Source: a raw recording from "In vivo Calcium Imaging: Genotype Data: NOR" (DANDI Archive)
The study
Male mice of an HIV-1 Tat transgenic line, a model of how this viral protein affects the brain, are imaged with a head-mounted one-photon nVista miniscope in sessions labelled novel object recognition. Tat(+) mice are compared with Tat(-) controls, with no drug treatment.

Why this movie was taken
It is one of many recordings made for the genotype comparison; this is a Tat(-) control, 99 days old. Left: fluorescence, fixed contrast. Right: the same field as dF/F above each pixel's 35th percentile, diffuse background removed, black to +8.8%; a neuron whose calcium rises should appear as a bright spot, but vessel and lens edges can flicker with movement. The clip is 59.64 s (200 frames, about 0.3 s each, 3 raw frames averaged) from about 3 min into a session of roughly 20 min, not chosen for any event. Pixels were binned 3x3 and rigid motion corrected; bleaching was not corrected. Indicator, brain region, scale and object-contact times are not given, so signals cannot be tied to behaviour, and one clip cannot show a genotype effect.

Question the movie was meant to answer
In this control mouse, does calcium activity appear during the minute, and if so where, when and how often?

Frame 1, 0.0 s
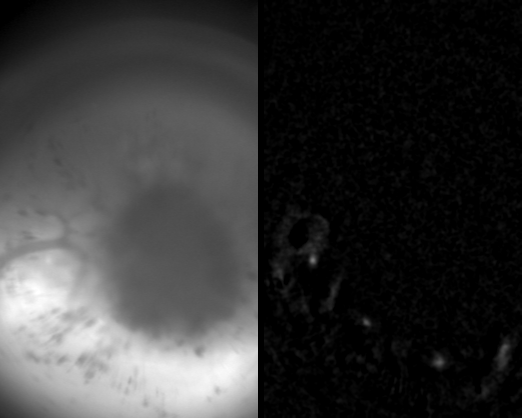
The system is a patch of living brain in a freely behaving control mouse, whose neurons carry a fluorescent calcium indicator. When a neuron fires, voltage-gated channels let calcium into the cell body; the indicator binds it and brightens, then dims over a second or more as pumps and buffers clear the calcium. A transient therefore reports a spike or burst, smoothed in time. The minute tests which cells do this, and how often, without Tat protein expression.

At the start, a few cells already appear to hold raised calcium. Three compact, soma-like spots stand above their own baseline: one beside the dark, probably vascular band bordering the bright lobe, one at the margin of the dark central zone, and one in the bright tissue beyond it. They may be caught partway through transients, but one frame cannot show rise or decay, and uncorrected bleaching could lift early values. Across the band, a faint ring surrounds a dark spot; background subtraction leaves such a halo around a cell that is below its own baseline, so the ring need not mean firing or movement. The elongated streaks follow tissue and probable vessel edges and more likely reflect small brain movements. The central zone and the dim tissue on its far side are silent; absorbing blood, poor labelling or poor focus could hide cells there, so silence does not prove inactivity.

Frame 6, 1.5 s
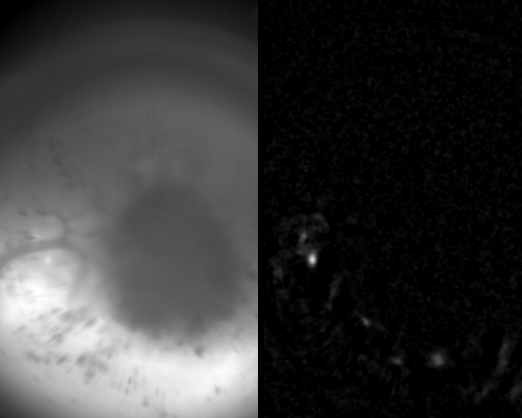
Two neurons facing each other across the probable vessel bordering the bright lobe are firing. In the first, beside the vessel, calcium climbs over about 0.6 to 0.9 s and then stays high, dimming only slightly by 1.5 s. A rise spread over several frames suggests that spikes kept adding calcium faster than pumps removed it, although the unknown indicator may add its own delay. The spot brightens in place and is also visible in the raw fluorescence, and neither bleaching nor a field-wide shift would explain that. This cell was therefore caught near the onset of its transient.

The second neuron lies in the ring's dark interior. Its raw fluorescence rises about 4% over the same 0.9 s, as a compact spot, but the dF/F view almost hides it because that cell's baseline is set high. The ring fades as the cell fills, as expected of a subtraction halo. Rising together could mean shared input or coincidence.

The two other early spots barely change, so neither shows a clear transient here; sustained calcium or an early bleaching offset could explain them. A weak spot emerges near the farther one between 0.9 and 1.5 s, possibly another cell beginning to respond.

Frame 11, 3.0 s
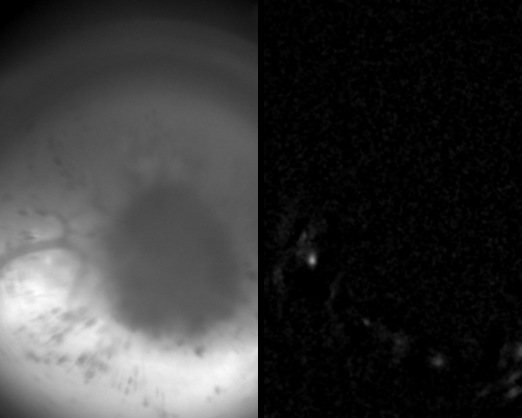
The neuron beside the probable vessel has passed its peak and is clearing calcium. Its signal falls gradually from 1.5 to 3.0 s but stays well above baseline, so firing has probably slowed or stopped while pumps extrude calcium and the indicator releases it. A few late spikes or slow indicator kinetics could each prolong this tail. The decline happens in place, as expected for one cell's transient. Across the vessel, the second neuron holds its raw fluorescence some 3 to 4% above its level at 0 s, so it has not cleared its own small load.

The weak spot near the farther soma fades in place after peaking at 1.5 s. A rise of about half a second and a fall over about a second would fit a brief, small transient, but at about 1% it remains doubtful. From 2.1 s a broader, diffuse patch appears between the two other early spots, then weakens by 3.0 s. Out-of-focus cells or neuropil could produce it, and streaks at the field's edge change over the same frames, so movement is also possible. The two early spots persist but dim, by about a third or more, without a new rise.

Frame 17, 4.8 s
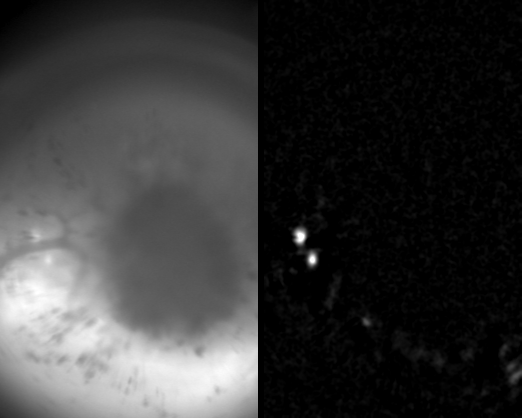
The second neuron, across the probable vessel from the first, is now firing strongly, and the first has fired again. The second cell's calcium turns up at 3.3 s from its small early load, climbs steeply until about 4 s and keeps rising more slowly through 4.8 s, suggesting a burst with continued spiking. Its dF/F signal reaches the top of the scale at 4.2 s, but the raw fluorescence shows that the rise goes on. Its notched outline could mean two overlapping cells or partial shading by a vessel.

The first neuron changes little until about 3.9 s, then brightens in place through 4.8 s, well above its level at 3.0 s. Fresh calcium entry on an incomplete decay would add up this way. The two onsets differ by roughly 0.6 to 0.9 s, so scattered light from one cell does not readily explain both. This is the second time they have risen nearly together; shared input is possible, but two coincidences cannot show it.

The farthest early soma fades into diffuse background, consistent with calcium clearance or movement, while the soma at the central zone's margin persists.

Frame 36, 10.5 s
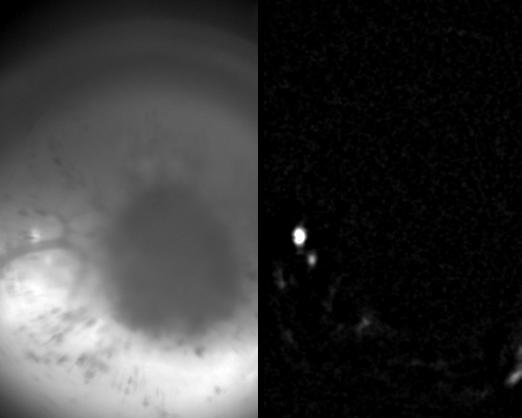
The two neurons flanking the probable vessel now diverge: the second sustains high calcium while the first clears its load. The second cell stays at the top of the dF/F scale from 4.8 to 10.5 s, while its raw fluorescence, which is not clipped, goes on rising to a plateau by about 9 to 10 s, roughly half as high again as at 5 s. A rise lasting some 6 s suggests continued or repeated spiking that outpaces the pumps, although slow indicator kinetics could contribute. The notch partly fills, which does not settle whether this is one cell or two.

The first neuron peaks near 5 s, dims by about a third by 7.0 s, then rebounds within a second almost to that peak at 7.8 s before declining steadily through 10.5 s. So quick a recovery probably marks a further burst. Its fall beside an undiminished neighbour argues against a shared focus or illumination change and shows that the two cells' activity is not locked together.

The farthest early soma brightens briefly at 5.1 to 5.7 s and fades again, as a small transient would. The soma at the central zone's margin persists within a broader, diffuse glow from 7.8 s, with a slight rise near 9 s; neuropil, out-of-focus cells or movement could explain the glow.

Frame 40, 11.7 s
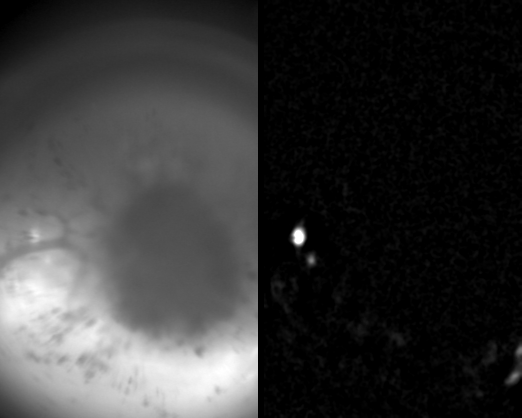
The second neuron keeps its calcium high while the first continues to clear. The second cell's dF/F signal is still at the top of its scale at 11.7 s, 7 to 8 s after it got there; its raw fluorescence is level over this interval, so calcium entry and removal are roughly balanced. Faint extensions above and below it could be calcium in processes, but scattered light is as plausible.

The first neuron dims gradually in place with no new rise. This fits calcium extrusion with little fresh spiking, and it remains above baseline.

The spot at the central zone's margin loses its compact core, falling steadily to about a third of its level at 10.5 s, while a dimmer patch just beside it fades more slowly. Calcium clearance in a small cell next to a second source or neuropil would look like this. Local sideways tissue shifts are too small to produce the change, although a focus shift remains possible. Another faint patch appears near the field's edge and is unassigned.

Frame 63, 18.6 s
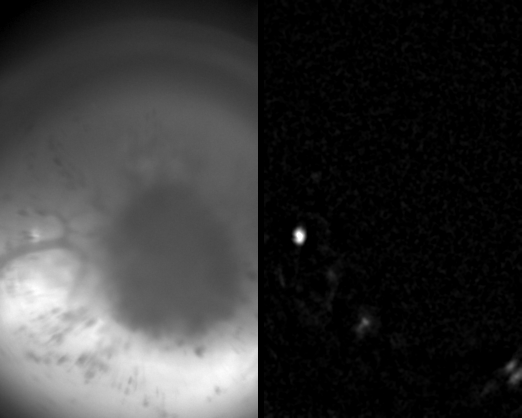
The first neuron has returned to its resting calcium, while the second has fired another burst on top of its long event. The first cell's signal shrinks in place from 11.7 s, is faint by 15 to 16 s and is gone at 18.6 s, with no clear new rise. About 10 s from its last brightening to baseline is long for passive clearance with common fast indicators, so sparse late spikes probably stretched the tail, unless this indicator is slow.

The second neuron falls by about a third between 11 and 15.3 s, recovers most of that by 17.4 s, then falls again through 18.6 s. The raw fluorescence and the size of the saturated core follow the same course. Its plateau is therefore not steady firing; spiking eased, resumed around 15.6 s and eased again.

On the lobe's outer margin near the first neuron, another cell probably fires. A compact spot appears at about 16.5 s, peaks at 17.4 s, about 2% up in raw fluorescence, and halves within 2 s in place.

At the central zone's margin, the same compact spot brightens at 13.5 s, fades by 15.3 s and returns from 18.0 s in the same place. Repeated small transients fit better than sideways movement, though a focus shift could contribute.

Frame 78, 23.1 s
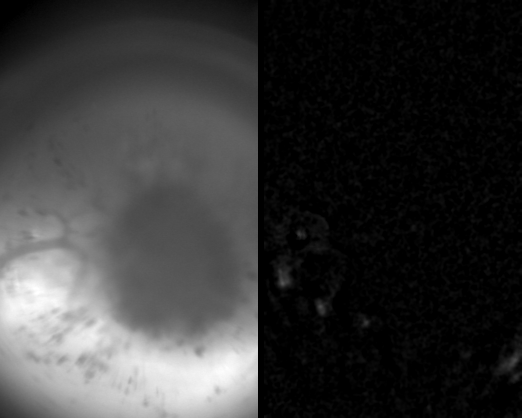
The second neuron has largely stopped replacing its calcium and is clearing the load. Its signal falls steadily in place from the top of the dF/F scale at 18.6 s, through intermediate levels at 21.0 to 21.6 s, to a faint remnant at 23.1 s. The raw fluorescence halves in about 3 s and is still 4 to 5% above its level at 0 s, so clearance is not complete. A smooth fall with no new rise fits extrusion and buffering with little fresh spiking. The main event has lasted nearly 20 s, so it was prolonged firing with at least one resurgence rather than one brief burst. The first neuron shows no clear new transient, and the cell that fired at 17.4 s fades to near baseline.

At 23.1 s, a diffuse patch within the bright lobe and a smaller spot at its far margin become brighter. Newly active cells or neuropil are possible, but vessel and lobe outlines have strengthened since 20.1 s, so movement may contribute. The spot at the central zone's margin peaks near 19.5 s, falls by more than half by 21.3 s and rises partly again around 22 s in one place, as small repeated transients in a dim cell might.

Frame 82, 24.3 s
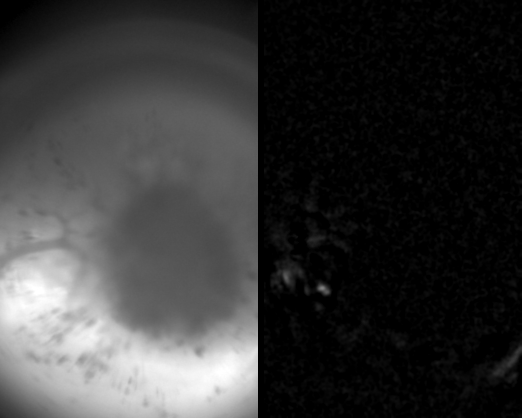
A cell at the far margin of the bright lobe has probably started a calcium transient. A compact spot is faint at 23.7 s, clearer at 24.0 s and brighter again at 24.3 s, with a weaker companion touching it, which fits calcium entry during spiking in one cell or two overlapping ones. It lies nearer the probable vessel than the small spot noted at 23.1 s, clearly separate from it. That older spot fades but is still visible, so a simple sideways shift of one source does not explain both. Still, the lobe's patch and the streaks at the field's edge change shape over the same frames, so movement could contribute. Whether the signal holds and decays in place will test whether this is a transient.

The second neuron drops out of the dF/F view just after 23.7 s, but it has not finished clearing. Its raw fluorescence is still about 4% above its level at 0 s, hidden because the baseline of so active a cell is set high; the faint ring returning around it is the matching subtraction halo. The diffuse patch in the lobe brightens while changing shape, favouring neuropil or movement over one cell. The spot at the central zone's margin fades again after 23.4 s.

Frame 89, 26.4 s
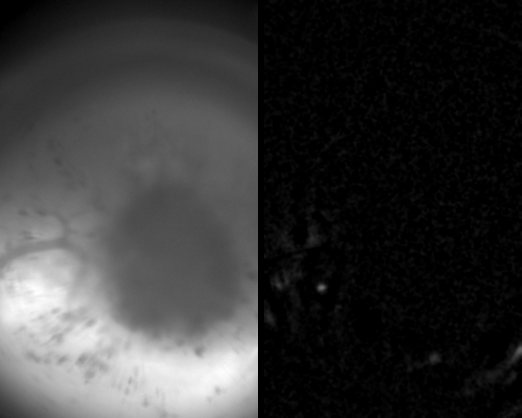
The cell at the far margin of the bright lobe has fired and is now clearing calcium, which supports the transient suggested at 24.3 s. Its signal climbs to a peak around 24.6 to 25.2 s, then dims by 26.4 s while staying compact and in place. A rise of about 1 s and an early decline suggest a short burst, unlike the second neuron's long event. The companion touching it on the side toward the central zone peaks slightly earlier, near 24.6 s, and is almost lost by 26.4 s. Those different time courses suggest an overlapping neighbour, though another part of the same cell is possible. The separate, older spot noted at 23.1 s has also faded.

In the bright tissue beyond the central zone, close to the farthest early soma, another small spot emerges at 26.1 s and is clearer at 26.4 s. It may be a cell starting to fire, but nearby edge streaks are also changing, so movement remains possible. The lobe's diffuse patch weakens and changes shape, still favouring neuropil or movement. The first two neurons show no clear new transient.

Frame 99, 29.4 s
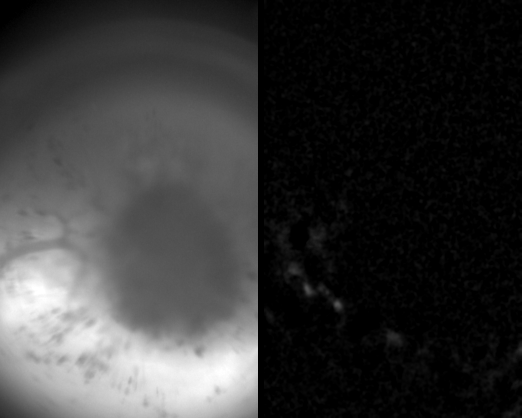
A neighbouring cell has fired between the bright lobe and the central zone, while the lobe-margin cell keeps clearing its calcium. The new cell's signal is faint at 27.0 s, distinct by 27.3 s, strong from 27.9 to 28.8 s, then weaker at 29.4 s. A rise within about 1 s, followed by this brief plateau and early fall, suggests a short burst. Vessel outlines flare at its onset, but the cell stays bright and in place after they fade, so movement alone is an unlikely cause. The lobe-margin cell dims gradually throughout, so the two did not fire together, and one shifting source does not explain both.

By 29.4 s, a small spot and a broader patch strengthen on the lobe side. They could be further cells or neuropil becoming active, or movement.

The candidate beyond the central zone fades by 27.9 s without growing, so firing there remains unconfirmed. A diffuse patch returns at the zone's margin, still without a clear transient.

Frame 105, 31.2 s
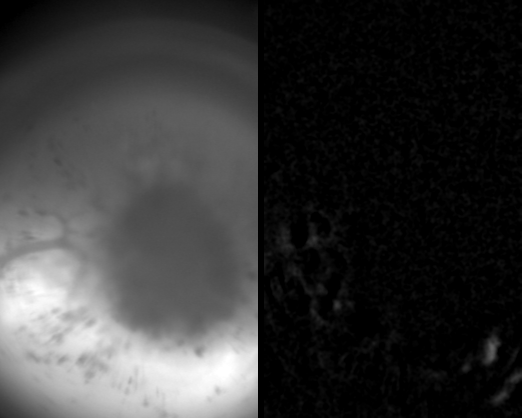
A new source in the bright tissue beyond the central zone, near the field's edge, may be starting a calcium transient. Its signal is faint at 29.7 s, builds over about a second and stays strong in place through 31.2 s, as repeated spiking would produce. However, the source is elongated, and streaks along the nearby field edge strengthen at the same time, so a tissue shift against the steep brightness gradient could contribute. A compact, gradual decay after the streaks fade would favour a cell.

The cell between the bright lobe and the central zone continues to clear its calcium, dimming in place to a weak remnant by 31.2 s. Its whole event lasted roughly 4 s, supporting a short burst. The lobe-margin cell also falls to near baseline. The small spot on its lobe side, which had sharpened at 29.1 s, fades in place over about 2 s, as a small transient would, although its long outline leaves neuropil possible. The broader patch fades without a clear transient, while outlines around the vessel reshape, favouring movement or neuropil there. The diffuse patch at the central zone's margin also disappears without a clear transient.

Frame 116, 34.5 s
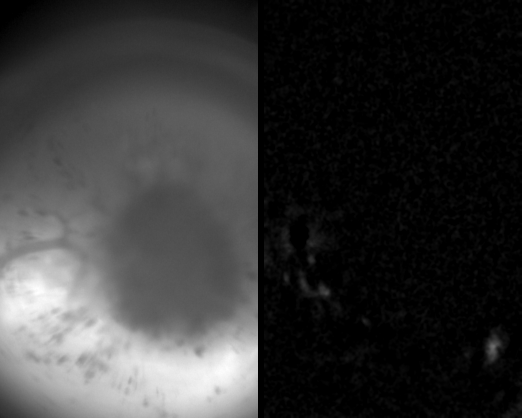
The first neuron, beside the probable vessel, fires again after about 13 s at rest. Its spot reappears at 31.5 s, peaks at 32.1 s and then decays in place, halving in under 3 s and leaving a faint remnant at 34.5 s. The site matches its earlier transients, and raw fluorescence rises about 3%, roughly a third of its largest early peak. A rise within 0.6 s and a smooth decay suggest one short burst. The second neuron does not join it.

The source near the field's edge now behaves more like an active cell. It stays bright and in place through 33.9 s, although the neighbouring edge streaks have largely faded by 33.0 s, then dims at 34.5 s. This independence weakens the tissue-shift explanation from 31.2 s. A plateau of about 3 s suggests repeated spiking replacing calcium as pumps remove it, with the dimming marking the probable start of clearance. Its elongated, uneven shape could reflect two overlapping cells, a soma with a process, or light blocked by fine vessels.

Patches within the lobe then change; none shows a clear rise and decay in place, but the lobe-margin cell's own site begins to brighten at 34.5 s.

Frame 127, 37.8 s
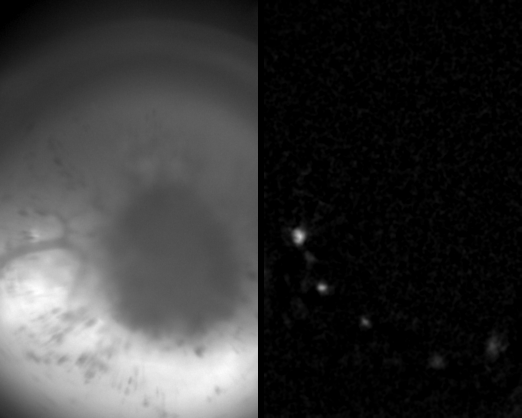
The second neuron, across the probable vessel from the first, has begun firing again. Its raw fluorescence drifts down until about 35 s, as the last of the previous load clears, then turns up at 36.0 s; the dF/F spot follows at 36.6 s and brightens through 37.8 s. The same position and notched outline support one cell reactivating. The surrounding glow fades as the cell fills, as expected of the subtraction halo around it.

The lobe-margin cell that fired near 24 s fires again. It steps up slightly at 34.8 s, then climbs sharply from 36.6 s to a peak at 37.5 s, at the same spot and almost as strongly as before. At the central zone's margin, the compact spot also grows from 36.0 s and peaks near 37.5 s. Three sites rising within about a second could share input; movement explains this poorly, since each brightens at its own fixed place and by more than local shifts could produce. The first neuron keeps only a weak, fading remnant.

The source near the field's edge dims gradually in place, as expected for calcium clearance, which supports it being cellular. Near the farthest early soma, a weak spot appears, fades and returns slightly displaced, which could be two dim neighbours or movement.

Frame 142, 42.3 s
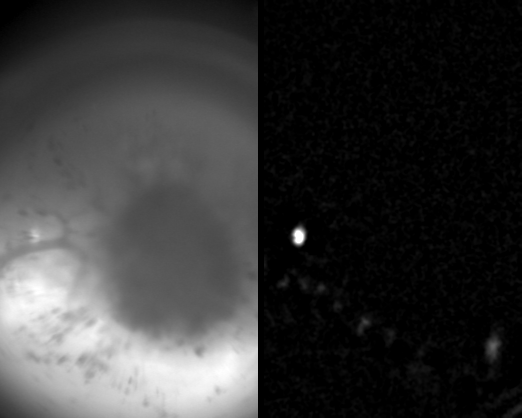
The second neuron has fired a stronger round of spikes, driving its calcium higher in two steps. After the initial rise its signal dips slightly around 38.7 to 39.0 s, then jumps to the top of the dF/F scale by 40.2 s, and its raw fluorescence goes on rising through 42.3 s. New calcium entering before the first load had cleared would add up this way, and sustained spiking probably drives the continuing climb. Its fixed position and notched outline confirm that the same site is active again. The first neuron shows no new transient.

The lobe-margin cell's signal fades in place, more than halving in about 3 s, as a short burst clearing calcium would. Between the lobe and the central zone, the cell that fired around 28 s brightens again from 39.3 s, peaks at 39.9 s and fades slowly. This response is about half as large as its first, so probably fewer spikes.

At the central zone's margin, the spot fades by 40.5 s and returns as a compact core at 41.4 to 42.0 s in the same place, with a diffuse patch beside it by 42.3 s. This supports a dim cell with small repeated transients. The field-edge source dims, then strengthens by 42.3 s; renewed firing is possible, but nearby streaks also vary.

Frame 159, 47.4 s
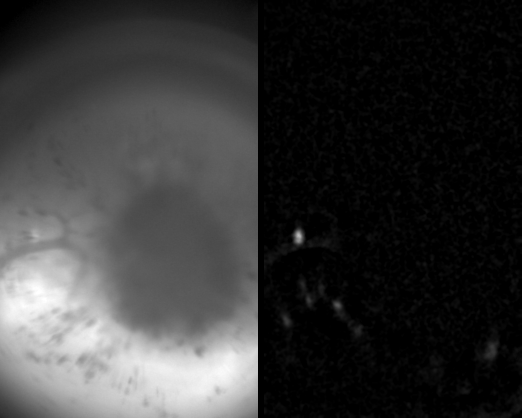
The second neuron has ended its second bout of firing and is clearing calcium. Its dF/F signal stays at the top of the scale through 45.6 s, but its raw fluorescence peaks near 43 s and is already falling by 45 s; the core narrows by 46.5 s and is clearly below the top at 47.4 s. Spiking therefore probably eased within the apparent plateau. Vessel outlines strengthen at 47.4 s, so movement may distort the last value, but the decline began earlier. The first neuron remains quiet.

Between the bright lobe and central zone, the cell that fired around 28 and 40 s fires again. It is weak at 44.7 s, climbs to a peak at 45.6 to 45.9 s and is fading in place at 47.4 s. Its raw rise is almost as large as its first, which local tissue shifts could not produce. The crescent within the lobe appears at 42.6 to 43.2 s and then breaks up, favouring neuropil or movement. Beyond the central zone, the farthest early soma's site brightens briefly at 45.6 to 46.2 s.

The field-edge source climbs to a peak at 45.0 s and halves in place within about 2.5 s. Renewed firing and clearance fit this rise and decay, although its tilting shape and varying edge streaks leave some contribution from movement.

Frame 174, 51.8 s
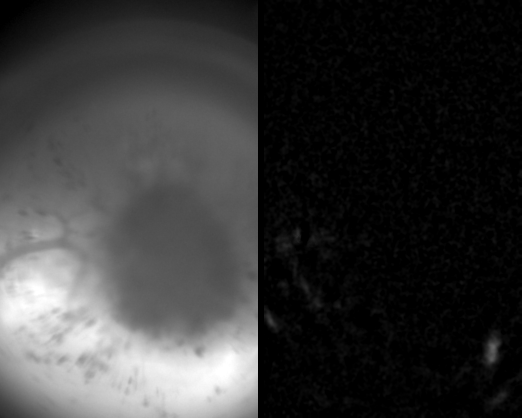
The second neuron is still clearing the calcium from its second bout. Its dF/F signal falls in place from 47.4 s to a faint spot by 49.7 s and a remnant at 51.8 s, but its raw fluorescence is still about 5% above rest, roughly a third of its peak, so the tail is longer than the dF/F view suggests. The fall resembles its first, as expected for extrusion with little fresh spiking. A slight rebrightening at 50.6 to 51.5 s is strongest on the side where this cell is normally weakest and hardly changes its brightest part, so movement or a neighbour explains it better than spikes. The first neuron stays quiet.

The cell between lobe and central zone adds a further short burst: after falling to 47.4 s it rebounds at 48.0 s almost to its earlier peak, then fades in place by 50.3 s. Two bursts about 2 s apart, from one fixed spot, confirm it as a repeatedly active cell.

The field-edge source nearly vanishes by 50.3 s, then returns at 50.9 s and is strong and compact at 51.8 s. It has probably begun another burst. Curved edge streaks accompany the onset, so movement may contribute, but the source now far outshines them. A streak newly visible beside the lobe remains unassigned.

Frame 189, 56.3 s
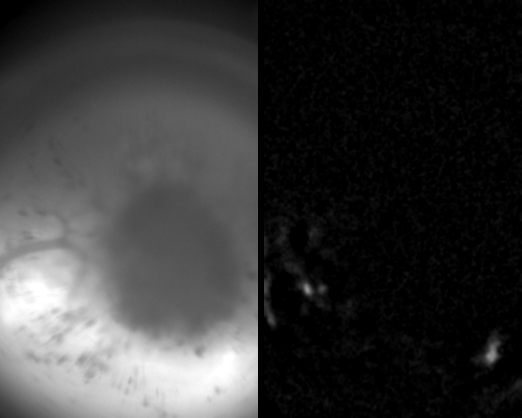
Overlapping cells at the far margin of the bright lobe fire one after another. The companion that touched the lobe-margin cell at 24 s probably fires first: a compact spot brightens at 52.4 s, peaks at 53.0 s and dims through 54.8 s, sitting about half a spot-width from the lobe-margin cell's own position. That cell then fires at its usual place from 55.1 s, peaks at 55.7 s and is fading by 56.3 s. The hand-over between two fixed sites favours two cells over two bursts in one.

On the lobe side, the elongated spot first seen near 29 s brightens by 53.3 s, dips, then is brightest around 56.0 to 56.3 s. Its outline runs into the lobe's streaks, so movement or neuropil may shape it. The site that brightened at 23 s, next to this group, also lights weakly from 52.1 s.

The field-edge source does more than hold its calcium. It climbs through 53 s, rises again to a peak at 55.4 s, its strongest of the clip so far, and is falling by 56.3 s. Repeated spiking with a stronger burst near 55 s fits, though an overlapping cell or a focus shift could add to the brightening of its lower end.

The second neuron's remnant disappears and its raw fluorescence is close to rest. The faint ring around it is the subtraction halo, not firing.

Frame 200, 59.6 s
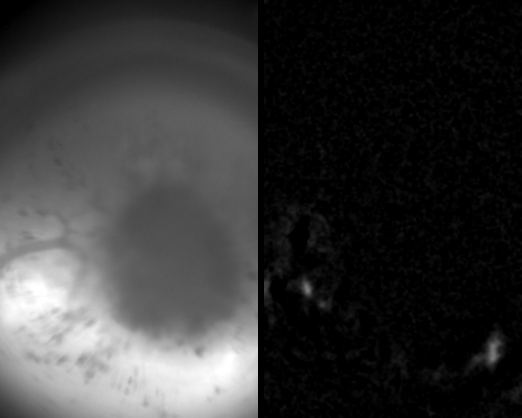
The cell at the field's edge still holds raised calcium as the clip ends, almost 9 s after its signal returned. It has fallen to about half of its 55.4 s peak, more slowly than after its 45 s transient, so some continued spiking probably offsets extrusion. The tail growing from its lower end follows nearby streaks and may be movement rather than a process filling with calcium.

At the lobe's far margin, the cell that fired at 55.7 s clears its calcium, nearly vanishing by 59.6 s. The elongated spot on its lobe side dips around 57.5 s and then recovers, supporting a separate source. The site beside them that lit at 23 and 52 s strengthens from 57.8 s, peaks at 58.7 s and weakens by 59.6 s, possibly a small transient.

So this control mouse does show calcium activity, clearly at five sites around the lobe, vessel and field edge, and probably at four or five weaker ones. The first neuron fires repeatedly in the first 8 s and once more at 32 s; the second has two long bouts about 33 s apart; the lobe-margin cell, the cell between lobe and central zone and the field-edge source each fire at least three times. The central zone shows no comparable spot even in raw fluorescence, but without knowing whether labelled cells lie in focus there, its silence remains hard to interpret.

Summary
The calcium indicator brightens when spiking admits calcium into a neuron, then dims as pumps and buffers remove it, giving a slow readout of firing; isolated transients here halve in about 2 to 3 s. The first cell, beside the probable vessel, peaks at 0.9, 5 and 7.8 s, clears by 18.6 s and fires once more at 32 s. The second, across that vessel, rises slightly in the first second, climbs from 3.3 s to a plateau near 10 s, dips at 15.3 s, recovers at 17.4 s, then clears slowly until about 35 s. It reactivates at 36.0 s, peaks near 43 s and is close to rest by about 56 s. Shorter transients occur at the lobe-margin cell (25, 37.5 and 55.7 s), between lobe and central zone (28, 40, 45.6 and 48 s) and, probably, at the lobe's outer margin (17.4 s). The field-edge source is active from 29.7 s, peaks again at 45 and 55.4 s and is still raised at the end. Sustained spiking probably maintains the long events, but spikes themselves were not recorded.

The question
The movie answers this largely. Calcium activity clearly appears: the second cell is near rest at 0 and 59.6 s but bright at 11.7 and 42.3 s, in the same place and in raw fluorescence too. It has two long events with onsets about 33 s apart, the first with a resurgence inside it. The first cell rises three times in 8 s and again at 32 s. Three other sites, at the lobe margin, between lobe and central zone, and at the field's edge, each fire at least three times from fixed positions, by more than local sideways tissue shifts could produce. Four or five weaker sites remain less certain, because neuropil, focus shifts and overlapping sources could contribute. The dF/F view clips the second cell and hides its slow tails, but the raw fluorescence does not. Silence in the central zone could reflect a lack of labelled cells in focus. One minute gives no reliable rate and no genotype effect.

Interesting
1. The second cell's events last about 15 to 20 s. They could reflect persistent firing, overlapping neighbours or, if the indicator is not neuron-specific, an astrocyte, whose calcium rises can last many seconds [PMC5524333]. Another control mouse of the dataset also shows many events of 10 s or more, so such length is not peculiar to this cell. The dip and recovery near 15 to 17 s favour repeated bursts. The recurrence is certain; the mechanism and cell type are not. Full-rate raw traces, source separation and identification of the labelled cells would test this.

2. The cells flanking the probable vessel rise together in the first second and within about 1 s of each other near 4 s, but the first then fires alone at 32 s and stays quiet when the second reactivates at 36 s. Occasional shared input or coincidence could explain this. I am confident that they diverge, but not that they are coupled. Correlating the whole session against time-shuffled traces would test coupling.

3. Two overlapping sources at the lobe margin fire almost together near 24.5 s but in sequence at 53 and 55.7 s, and the lobe-margin cell rises with the second neuron near 37 s. They could belong to a local group recruited in varying combinations. I am fairly confident that they are two sources, but not that they form a group, since background light shared between neighbours can mimic correlation in one-photon recordings [PMC5871355]. Source extraction and synchronized behaviour video would show whether the grouping recurs and whether it tracks object contact.

